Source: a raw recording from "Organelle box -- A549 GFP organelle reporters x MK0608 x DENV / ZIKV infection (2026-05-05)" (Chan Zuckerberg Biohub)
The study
Live human lung adenocarcinoma cells (A549), each well carrying one GFP organelle marker and one mCherry virus reporter, are imaged with or without dengue (DENV) or Zika virus, and with the replication inhibitor MK-0608 or its solvent DMSO.

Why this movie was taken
It is one of 16 fields of well C2, uninfected with DMSO, a vehicle control; with this marker the other listed condition is uninfected with 30 µM MK-0608 (well C3). Top left: GFP-TOMM20 (mitochondrial outer membrane). Top right: label-free phase, one plane. Bottom left: mCherry pAL40, a DENV infection sensor; from general knowledge, such sensors sit in the endoplasmic reticulum and move into the nucleus when cut by viral protease. Bottom right: merge, GFP green, mCherry magenta. Spinning-disk confocal, 0.353 µm per pixel, four frames at 0, 6, 12 and 18 h after the first. GFP is a maximum projection that may miss part of the cell depth; display uses gamma 0.7 and fixed contrast, bright parts can saturate, and bleaching, drift and focus are uncorrected. Cells can move, divide or detach unseen between frames. Fields of one well may overlap and are not independent replicates.

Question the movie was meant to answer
Without virus or antiviral, how do the mitochondria, the sensor signal and the cells look over 18 h, and does anything change?

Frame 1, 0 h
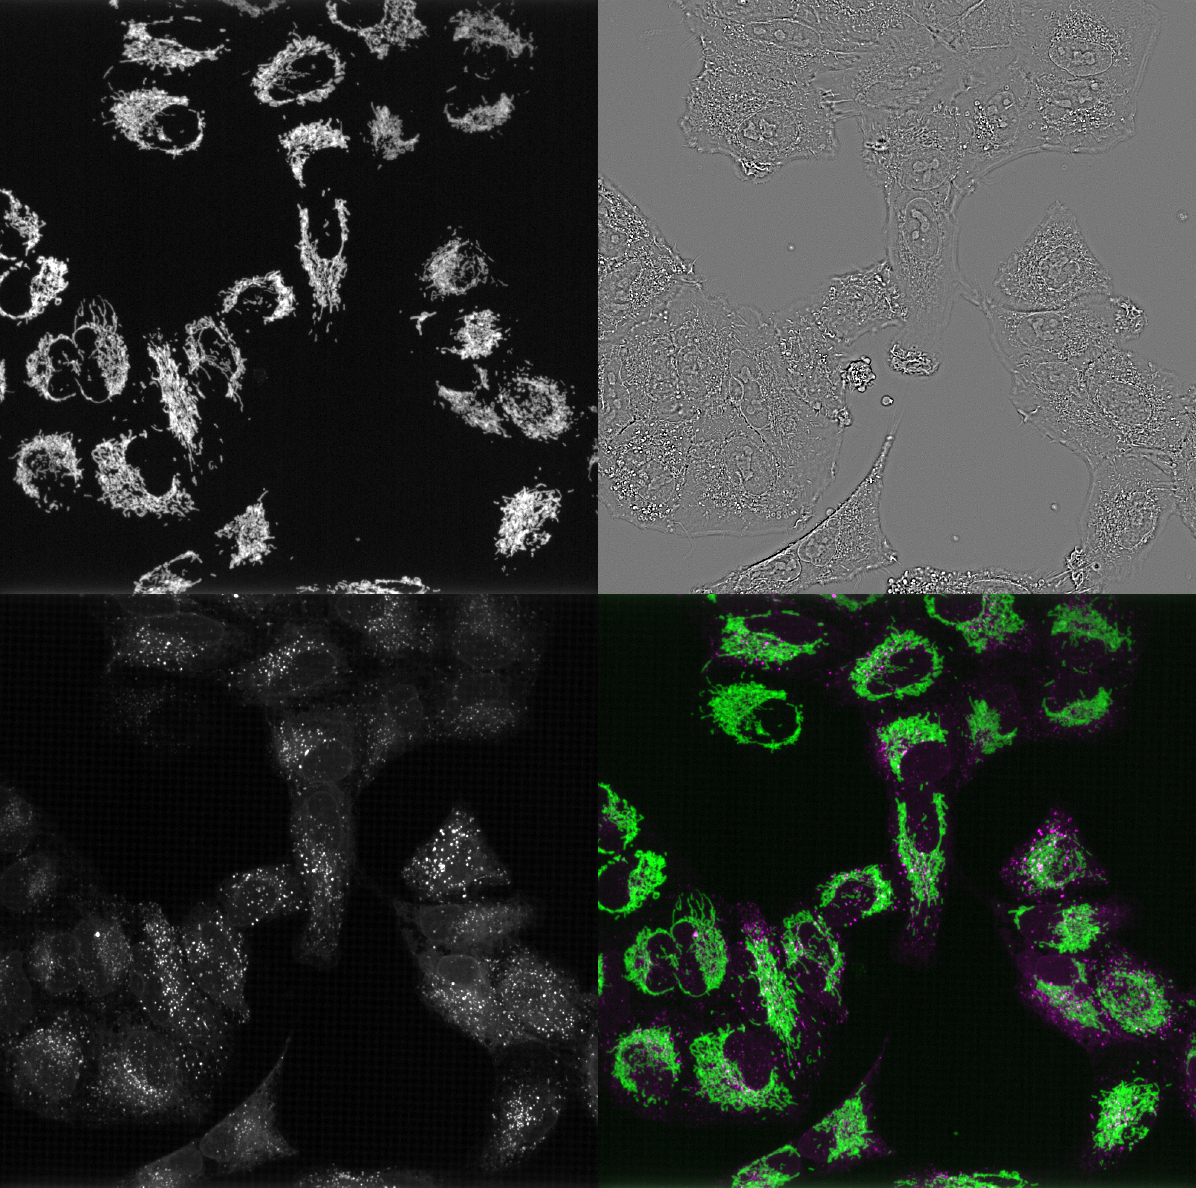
These A549 cells, an epithelial-like line from lung adenocarcinoma, are spread and attached in islands that touch only through narrow contacts, covering roughly two-thirds of the field and leaving free space to move or divide into. Phase shows flat cells touching their neighbours and nuclei with prominent nucleoli, which fits active ribosome production. One compact, blebbed body in the gap beside the left island holds no sensor and only a trace of TOMM20 signal, so it is probably a dead-cell remnant. Some granular patches at cell margins overlie sensor-containing cytoplasm and are more likely ruffling or retracting edges.

GFP-TOMM20, part of the import receptor on the outer mitochondrial membrane, reveals dense threads and short tubules packed around the nuclei and thinning toward the cell edges. Mitochondria normally balance fusion against fission while motors carry them along microtubules; here they are neither broadly fragmented nor collapsed. One mitochondrial network wraps around two adjoining nuclei, which belong to a binucleate cell or a closely apposed pair.

The mCherry sensor should stay tethered to the endoplasmic reticulum until viral protease frees it to enter the nucleus. It forms a dim haze that outlines many nuclei, as the endoplasmic reticulum does where it continues into the nuclear envelope, plus many bright cytoplasmic puncta; no nucleus stands out as strongly filled. The puncta may be lysosomes holding acid-resistant mCherry, or sensor aggregates. Their abundance varies greatly, from a nearly sensor-free cell at the edge of the upper island to heavily loaded ones, probably reflecting uneven expression.

With no virus present, the next 18 h test how much mitochondria, sensor and cell arrangement change on their own under DMSO.

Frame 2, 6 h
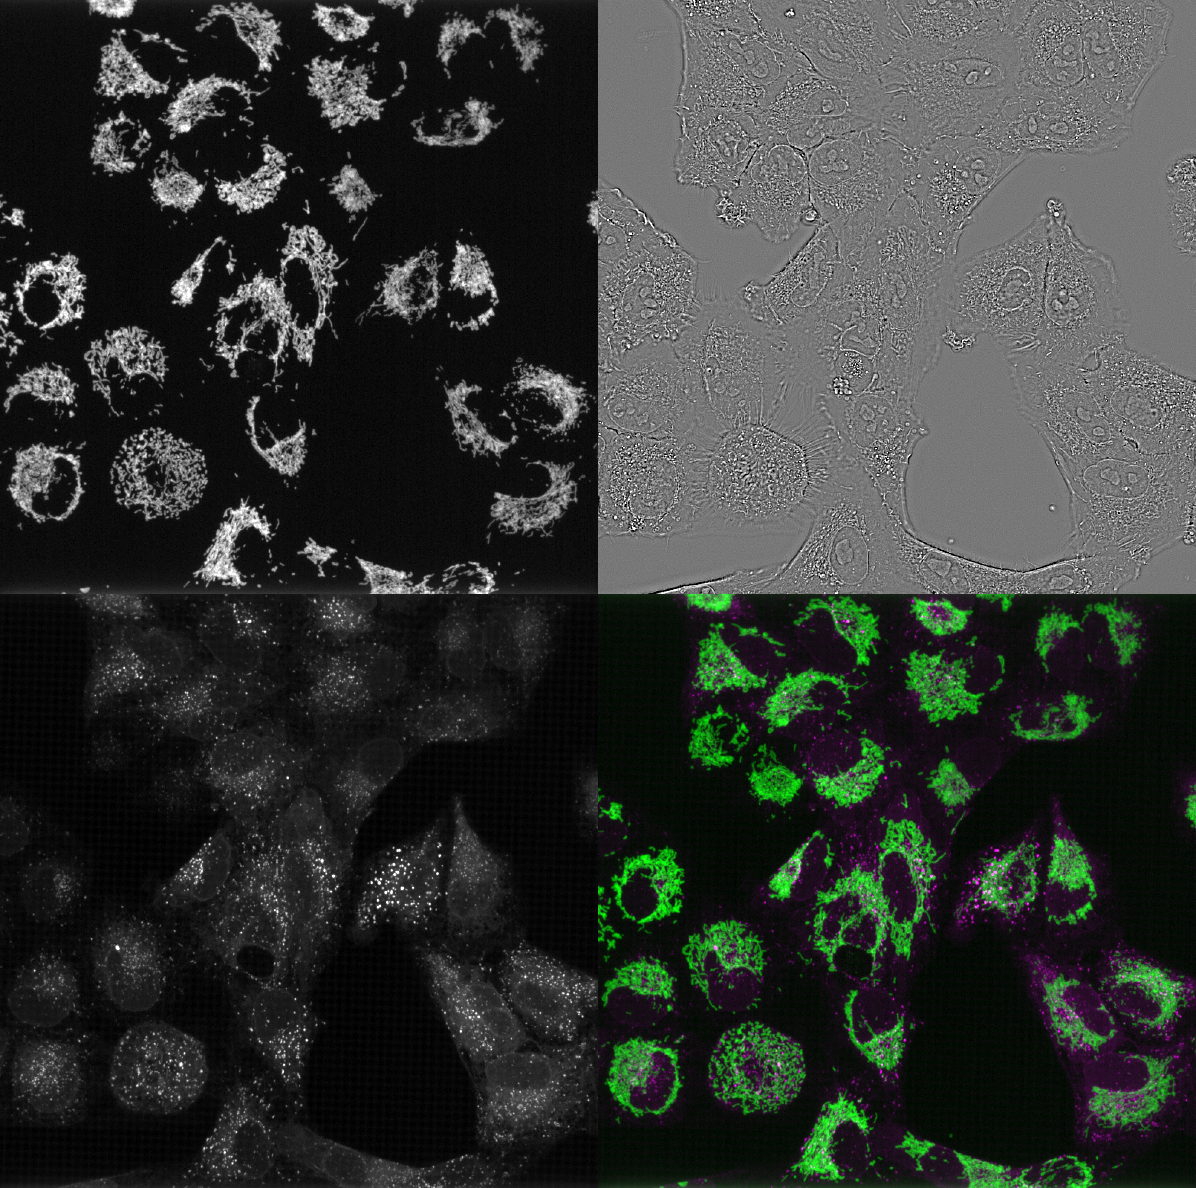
The uninfected A549 cells remain motile and are apparently cycling: the narrow bridges that already linked the islands at 0 h have widened into broad contacts as cells spread and crawl, and cells now cover roughly 80% of the field. At the edge of the upper island, where one nearly sensor-free cell lay at 0 h, two small nearly sensor-free cells now adjoin, each with about half the earlier cell's area of mitochondria. They are probably its daughters, having shared both its mitochondria and its low sensor content. The apposed nuclei in the left island now lie in separate cells, so they were probably a pair rather than one binucleate cell.

Another cell in the left island has partly rounded, leaving radial retraction fibres anchored around a body still about 34 µm across. Its mitochondria are short pieces scattered throughout, with only a small central clearing, sensor puncta are equally dispersed, and no nuclear outline remains. This fits early mitosis, when CDK1 is known to phosphorylate the fission protein DRP1 and promote its recruitment to mitochondria (PMC8595210) so that they can be shared out; chromosomes are unlabelled, so this is an inference. Neighbours keep perinuclear threads, arguing against general stress.

In the centre, a cell's mitochondria and sensor skirt a round void, about 11 µm across, holding a granular body. It lies almost where the compact remnant lay free at 0 h and carries the same trace of TOMM20-channel signal, so the cell has probably engulfed or surrounded that remnant.

The sensor remains mostly punctate and unequal between cells. Several nuclei show faint haze, as some did at 0 h, so this is probably baseline rather than cleavage.

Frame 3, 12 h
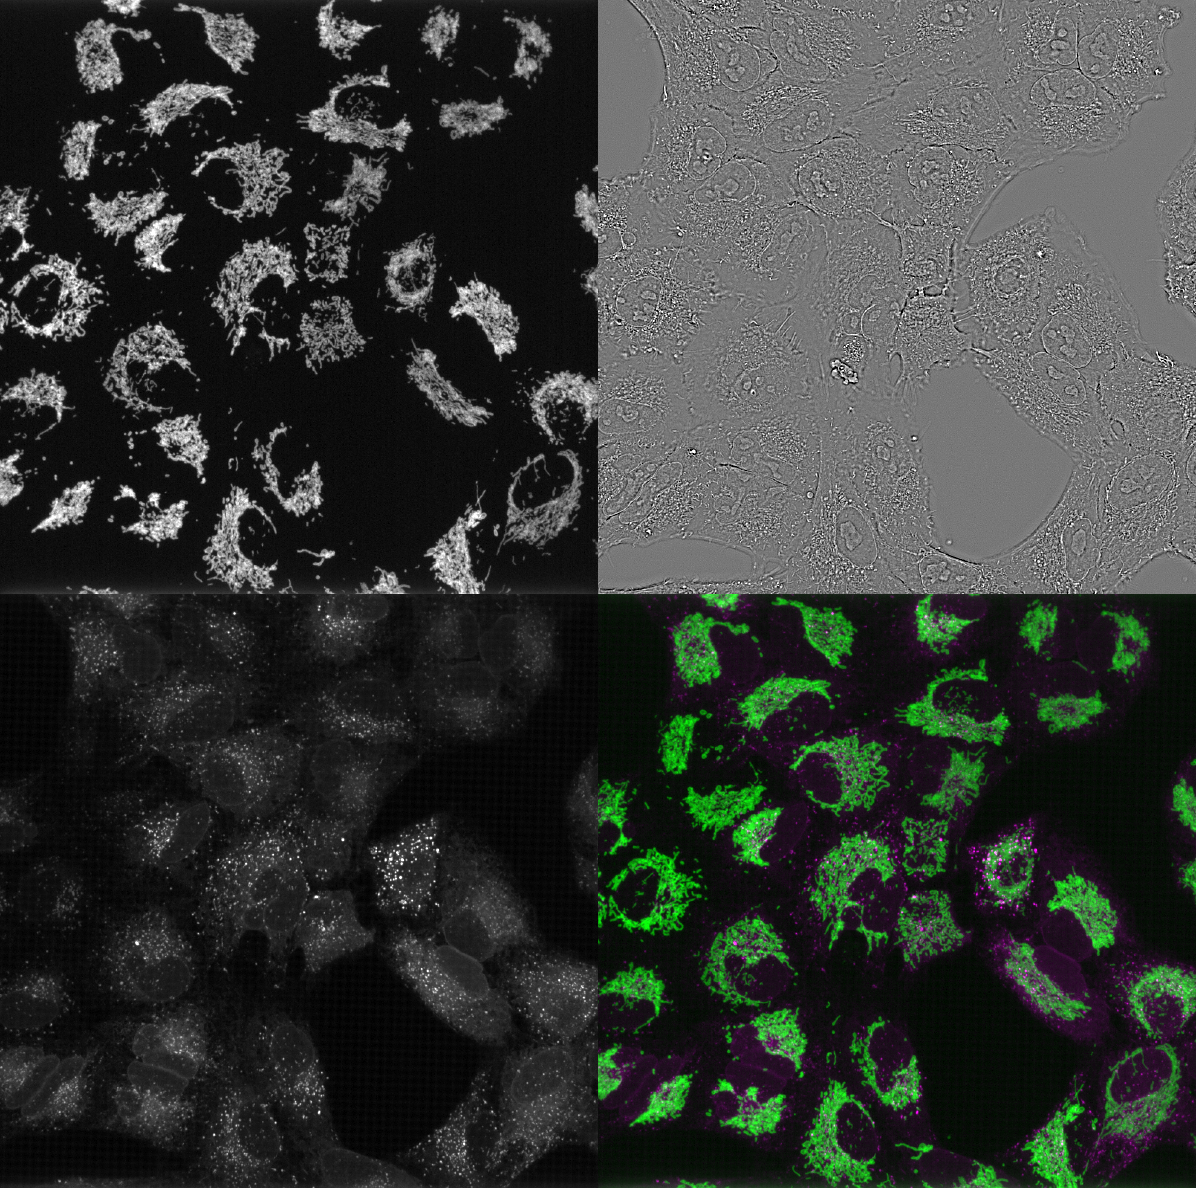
Cell division is probably adding cells to the uninfected culture. Where the rounded cell stood at 6 h, two flattened cells now lie with adjoining nuclei and separate mitochondrial networks, which strengthens the mitosis reading although its completion fell between frames. The cell to its left seems to have been replaced by a similar pair.

In the centre, two small, compact neighbours carry short mitochondria scattered across their bodies, with little nuclear clearing. They are probably recent daughters of the elongated cell seen there at 6 h, not yet respread or with their networks rebuilt; local contraction is an alternative, since clefts have opened between them and toward the right-hand island. Most other cells keep perinuclear threads, so shortening looks tied to the division cycle rather than general damage.

The sheet keeps closing in on the central gap, already surrounded by cells at 6 h, which has lost about a quarter of its area; cells now cover roughly 87% of the field. The granular central body persists in its sensor-free void, with mitochondria mainly along one side.

Sensor puncta remain cytoplasmic and unequal: the brightest cell at 6 h is still brightest, suggesting stable expression differences, and the nearly sensor-free pair in the upper island stays dim. No nucleus fills strongly, as expected without viral protease.

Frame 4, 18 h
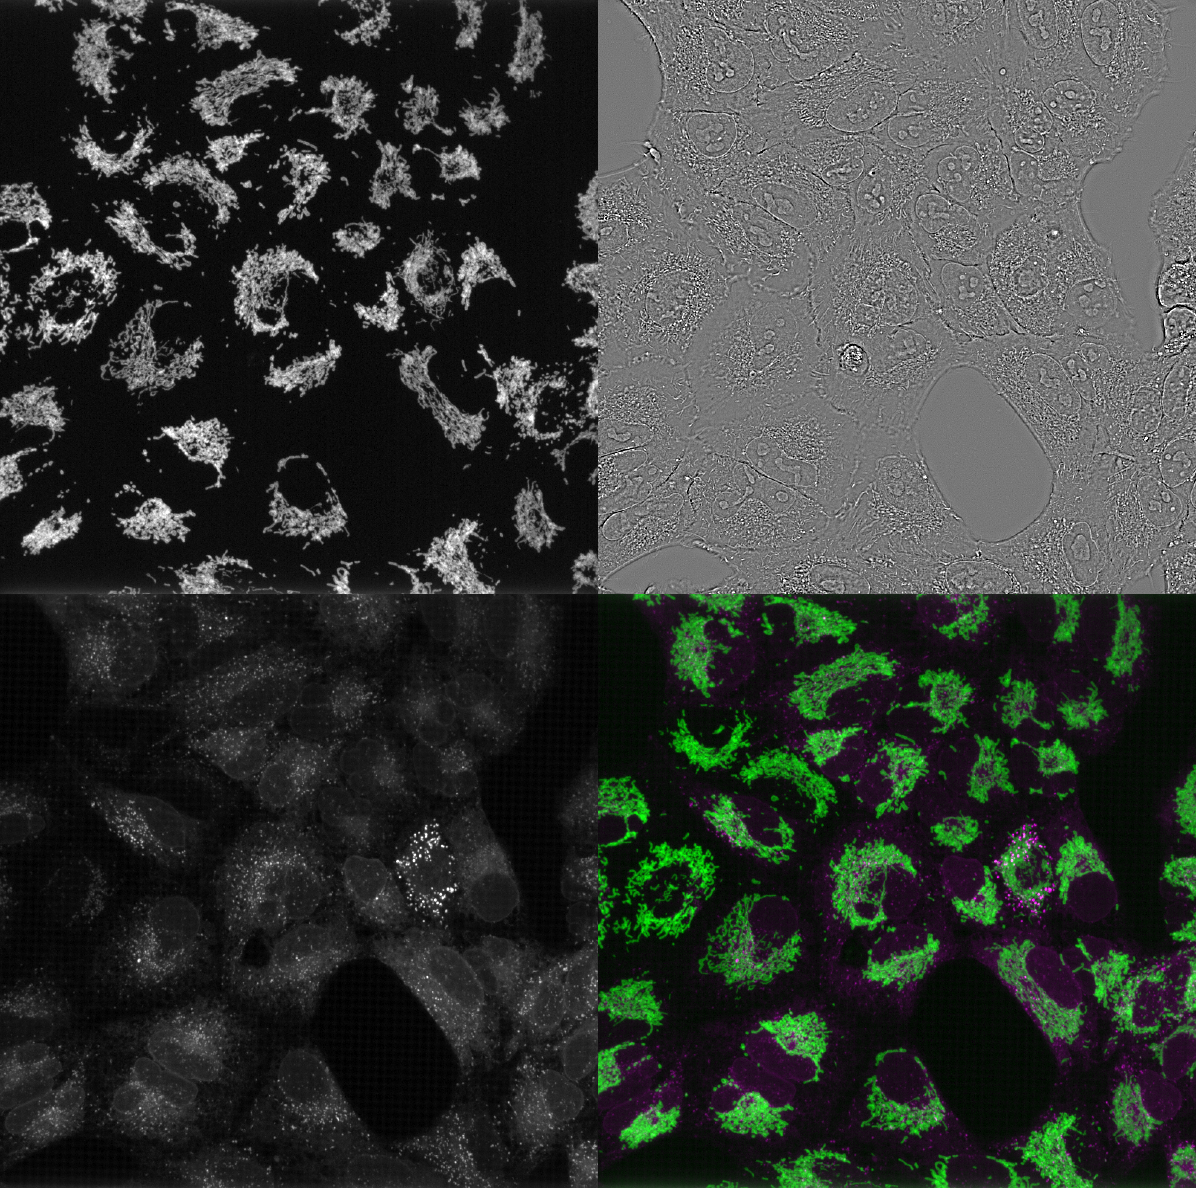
The uninfected A549 cells are forming a denser, more continuous sheet that covers about 90% of the field. Division probably contributes strongly in this interval: in the upper and right-hand islands, several cells seen at 12 h have given way to closely set, smaller cells with small nuclei, though immigration is not excluded. The upper island has advanced into the space beside it, and the central gap has shrunk to a smooth oval. At the right-hand edge, two compact cells with sharp outlines touch each other, perhaps newly divided or rounding up.

No compact cells with scattered mitochondria remain in the centre. The flattened cells there carry networks gathered beside clear nuclei, as expected if daughters had respread and rebuilt their networks, though six-hour gaps leave identities uncertain. Other cells keep perinuclear threads and tubules, without general fragmentation or collapse.

The brightest sensor cell now has its puncta crowded into a ring around the nucleus, some touching. Most individual spots are no larger than before, so this looks like repositioning or clustering rather than clear lysosome fusion or aggregate growth; its mitochondria remain threadlike. Elsewhere puncta are mostly finer and dimmer, which may be bleaching, and nuclei show at most the baseline haze. The round central body persists in a sensor-free void about 10 µm across, no longer closely skirted by mitochondria.

Over 18 h, then, this field shows crowding and probable division, without clear mitochondrial damage or sensor activation.

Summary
A549 cells held their mitochondria in a perinuclear balance of fusion and fission while they spread, crawled and probably divided. At 0 h the islands touched only through narrow bridges, with TOMM20-labelled threads and tubules thinning toward the cell edges. By 6 h the contacts had broadened, one nearly sensor-free cell had apparently become two, and another cell had partly rounded on retraction fibres with short mitochondria dispersed throughout its body, as expected in early mitosis. At 12 h two flattened cells with separate networks lay in its place, and two compact central neighbours carried scattered, short mitochondria. By 18 h no such compact cells remained in the centre, several more small, closely set cells had appeared, and a denser sheet surrounded a shrunken gap. Network shortening therefore seems tied to probable division and reversible, although no division was followed from start to finish. The sensor, expected to stay on the endoplasmic reticulum without viral protease, remained mostly as unequal cytoplasmic puncta over a dim haze that outlined nuclei. One cell stayed brightest throughout.

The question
Partly answered. Without virus or antiviral, most cells kept threadlike or tubular perinuclear mitochondria in all four frames; the clear exceptions, at 6 and 12 h, fit division. No nucleus filled strongly with sensor at any time, so there is no clear activation, though faint nuclear haze is part of the baseline. The main change was crowding: cell cover rose from roughly two-thirds to 90% of the field, the central gap shrank at every step, and separable mitochondrial networks rose by about half, from 25 to 39. The brightest puncta lost nearly half their brightness and TOMM20 about a tenth. Both signals also fell in three other fields of this well and two uninfected MK-0608 fields, so bleaching is a likely cause and the loss cannot be read as lower expression. Six-hour gaps hide divisions, deaths and mitochondrial dynamics. Without untreated or infected comparisons, this movie cannot show whether DMSO has an effect or how well the sensor detects infection.

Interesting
First, the probable daughter pair in the left island keeps its nuclei adjoining and its mitochondria on the outer, opposite sides at 12 and 18 h, and the pair beside it looks similar. Sisters may inherit mirror-image polarity. The arrangement is fairly clear, but kinship is inferred. Imaging every 5–10 minutes with DNA and centrosome labels would test it.

Second, a granular body lies free in the gap at 0 h; from 6 h a similar body at almost the same place, with the same trace of signal in the TOMM20 channel, occupies a sensor-free void about 10–11 µm across at 6 and 18 h. This favours an engulfed or surrounded remnant over a new vacuole, although debris lying on and indenting the cell remains possible. Phase and fluorescence z-stacks with membrane and LAMP1 labels could distinguish these.

Third, sensor level seems to pass from cell to cell line: the nearly sensor-free cell at 0 h is followed by two nearly sensor-free neighbours through 18 h, while the most loaded cell stays loaded with intact mitochondrial threads, its puncta gathering around the nucleus. Low expression is probably inherited, so a dim cell could miss infection and yet look uninfected. Tracking at short intervals, then infecting cells sorted by sensor level, would test it.

